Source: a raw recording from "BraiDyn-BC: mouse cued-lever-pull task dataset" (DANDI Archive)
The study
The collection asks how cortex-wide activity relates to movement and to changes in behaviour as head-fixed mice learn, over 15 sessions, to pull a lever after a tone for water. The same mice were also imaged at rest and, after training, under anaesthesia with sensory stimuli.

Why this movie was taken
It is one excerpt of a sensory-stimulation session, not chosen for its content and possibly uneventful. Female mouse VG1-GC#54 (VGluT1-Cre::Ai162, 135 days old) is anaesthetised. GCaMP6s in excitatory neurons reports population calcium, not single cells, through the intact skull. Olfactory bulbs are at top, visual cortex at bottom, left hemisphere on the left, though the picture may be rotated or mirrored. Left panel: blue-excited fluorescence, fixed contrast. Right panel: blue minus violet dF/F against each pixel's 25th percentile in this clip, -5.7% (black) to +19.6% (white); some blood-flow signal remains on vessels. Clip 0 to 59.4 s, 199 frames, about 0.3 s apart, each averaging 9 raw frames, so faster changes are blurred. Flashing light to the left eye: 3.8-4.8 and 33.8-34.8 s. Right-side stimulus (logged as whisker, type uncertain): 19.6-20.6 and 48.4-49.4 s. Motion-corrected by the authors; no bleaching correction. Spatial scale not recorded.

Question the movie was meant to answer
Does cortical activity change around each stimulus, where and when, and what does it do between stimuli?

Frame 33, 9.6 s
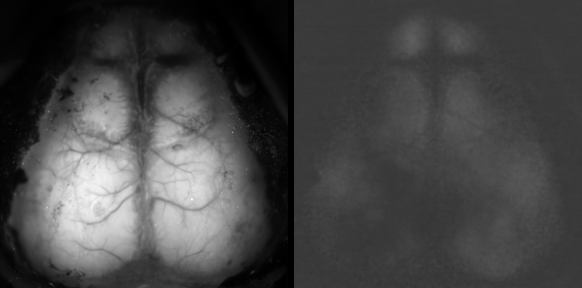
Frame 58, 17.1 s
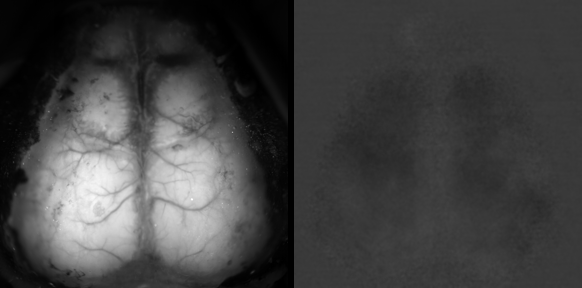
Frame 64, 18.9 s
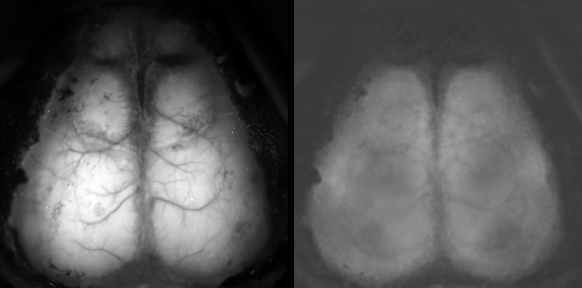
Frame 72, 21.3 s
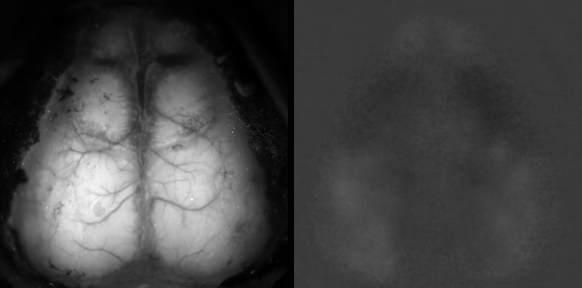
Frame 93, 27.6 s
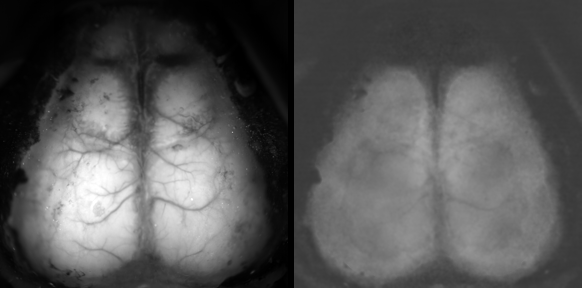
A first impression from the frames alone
Up states that end in the anterolateral strips precede deep silence, and the strips also restart the cortex. Seen: at 11.7 s and 25.2 s only the paired strips are bright while posterior and medial cortex is below baseline, with a sharp medial edge. Deep silence follows (13.5-15.0 s, and about 26 s by the notes), and the strips are active first again at 27.0 s. A faint version at 52.2 s precedes a milder quiet state. Inference: the place where an Up state ends may predict how deep and long the next Down state is. These strips may have separate thalamic drive, perhaps tied to orofacial or licking circuits in trained mice, which is only a guess.

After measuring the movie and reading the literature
Front-side cortex sometimes switches off last
In one-minute recordings of three anaesthetised mice, clearly in two and weakly in the third, matching strips along the front-side edge of both hemispheres were at times active while the rest of the visible cortex was quiet, but silences that followed such strip-last activity were not measurably longer than others.

The claim that strip-last activity forecasts a long silence was tested and not supported; wave direction, drive and cause were not tested. What remains is where activity ends and starts.

Under anaesthesia this mouse's cortex alternates between active and silent periods. Around 11-12 s activity drains from posterior cortex, then from medial and limb cortex, and survives in two mirror-image strips along the anterolateral edge (frames 38-44). The same happens at 25 s and, unremarked by the first reader, at 44.5 s: three clear cases in 20 silences, six by the looser one-frame count. The strips reach 5-7% at 11.7 and 25.2 s while the rest is at or below baseline; raw blue agrees. Averaging over 0.3 s cannot make lags of 0.6-1.2 s, though it makes one-frame differences unreliable. The case at 52.2 s is unconvincing.

Do other mice do it? In rec_16130694 strip-only activity is frequent (12-32 frames by setting, against 0-3 for medial-only or posterior-only), and 11 of 18 silences end strip-first. In rec_16130852 posterior-only frames are commoner than strip-only, and no silence of 18 ends strip-first. So the pattern is clear in two of three mice. Even there the rest is on without the strips almost as often as the reverse. Being first is not the same as restarting the cortex.

Does a strip ending precede deep silence? Strip excess goes with a deeper trough in the rest (rho -0.73), but the rest is already silent and decaying while the strips are active. The strips themselves fell only to -0.6% after the second ending. Timed from when everything is off, 17 of 56 silences after strip-only endings were not longer (-0.07 s, p 0.80). The rest was lower (p 0.03, mainly one mouse), which decay could explain but I did not model. The main clip leans the claimed way at every setting without significance, one setting in rec_16130852 is significant in that direction and one in rec_16130694 in the opposite one. A weak effect is not excluded.

My reading, inferred at about 65%, is slow waves along the front-back axis, for which the anterolateral edge can be a last or first station. Both directions are in print (PMC5401891, PMC10011502). The strip pair as a last or first site I did not find in passages read; PMC5401891 says its window missed very lateral and frontal cortex. The source passages read do not discuss spontaneous waves, and no video exists to test orofacial drive. Next: the full 15-minute sessions of all 25 mice, with atlas, violet channel and flow maps, and strip-only event rate as the outcome.

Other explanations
1. Strip endings forecast or cause long silence, about 15%. For: the longest silence in the main clip (3.0 s); 3.0 s and 2.4 s silences in rec_16130694 after one-frame strip endings, the latter with its deepest rest trough, tied (-3.1%); main clip leans this way in all six settings (+0.16 to +0.44 s, p 0.19-0.71); one setting in rec_16130852 gives 2.90 vs 1.33 s, p 0.01. Against: the endings at 25.2 and 44.7 s were followed by 1.2 and 0.9 s; the second longest main silence (2.4 s from 20.4 s) and the longest in the other mice (4.2 s, 3.9 s) did not follow strip-only endings; one setting in rec_16130694 is opposite, p 0.04.
2. Separate thalamic or orofacial drive, about 15%, compatible with the best explanation. For: bilateral locking, strip-only bumps inside silences in rec_16130694, similar patterns in the awake mouse. Against: rec_16130852 has no strip-first start. No video exists for the session, so untested.
3. Blood flow or subtraction, about 3%. For: violet alone not available; dim edges. Against: same course in raw blue, rise within a few 0.3 s frames, shape not vessel-like by eye.
4. Indicator decay slower at the strips, about 3%. Against: strip decay is 0.86-0.90 s vs 1.03-1.54 s elsewhere (different fit windows), and strips also lead onsets.
5. Stimulus response, about 5%. Main-clip endings begin at least about 4 s after stimulus offset. Not tested in the other mice, where some strip events fall near a stimulus.
6. Averaging, display or excerpt: 9-frame averaging blurs order within 0.3 s, so one-frame leads and lags are at the limit, but cannot create 0.6-1.2 s lags. The 25th-percentile baseline sets what counts as below zero. One-photon imaging blurs edges. A chosen minute may over-represent such events.
7. Training effect: untestable, no untrained anaesthetised mouse.

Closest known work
Nearest, opened by keyword: PMC5401891, voltage imaging, mice, barbiturate. Same: repeatable wave motifs in both directions, including visual to motor. Differs: no anterolateral strip pair or silence after the wave in passages read; states that its window missed very lateral and frontal cortex and that further motifs may exist beyond it. Left as new: only the strip pair as last or first active site, with counts, in three mice.
PMC10011502 (opened): calcium imaging, ketamine/xylazine, two mice, right hemisphere; frequent front-to-back and rarer back-to-front waves; endings not analysed in passages read.
PMC9722264 (opened): mice, isoflurane slow waves and medetomidine persistent activity; spontaneous waves mostly front-to-back; evoked responses depend on refractory periods after spontaneous waves; no ending location in passages read.
PMC7835516 (opened): rats, isoflurane burst suppression; shifting focal onset, mirrored hemispheres, thalamic role; no fixed anterolateral site in passages read.
PMC7900541 (opened): rat visual cortex, Up and Down durations positively related in anaesthesia; one area only.
PMC5328594 (opened): spontaneous cortical motifs, thalamic neurons linked to several sensorimotor maps.
PMC7189682: opening only. PMC6608481 (Vanni and Murphy 2014): not in the open collection.

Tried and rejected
Depth or duration of the rest vs strip excess: correlated in the main clip and rec_16130852 (also strip end lag, main: -0.70 with depth, 0.67 with duration), rejected as prediction because the measure overlaps the strip event and was not corrected for multiple tests. The rec_16130694 lines of a check were cut off and not used.
Whole-field silence length: 18 comparisons over settings, two below p 0.05 in opposite directions, in different mice; treated as threshold noise.
Strip-only vs single-region-only counts: favour strips in main and rec_16130694, not in rec_16130852; against 'any of the rest on, strips off' the margin is small (17 vs 12, 18 vs 15) or reversed (4 vs 25).
Template match: best 0.99 main (partly circular, template taken from it), 0.88 and 0.89 other anaesthetised, 0.88 and 0.82 awake. Frames above 0.7: 12.6, 9.5 and 11.1% anaesthetised, 3.5 and 5.5% awake. Awake shapes differ (rounder frontal spots, dark limb and visual areas).
ROIs were drawn by eye partly on the event; other mice were aligned by midline and front edge only. No exact duplicate frames. Violet, breathing, jaw movement, full sessions, flow maps and a decay model: not done or not possible.

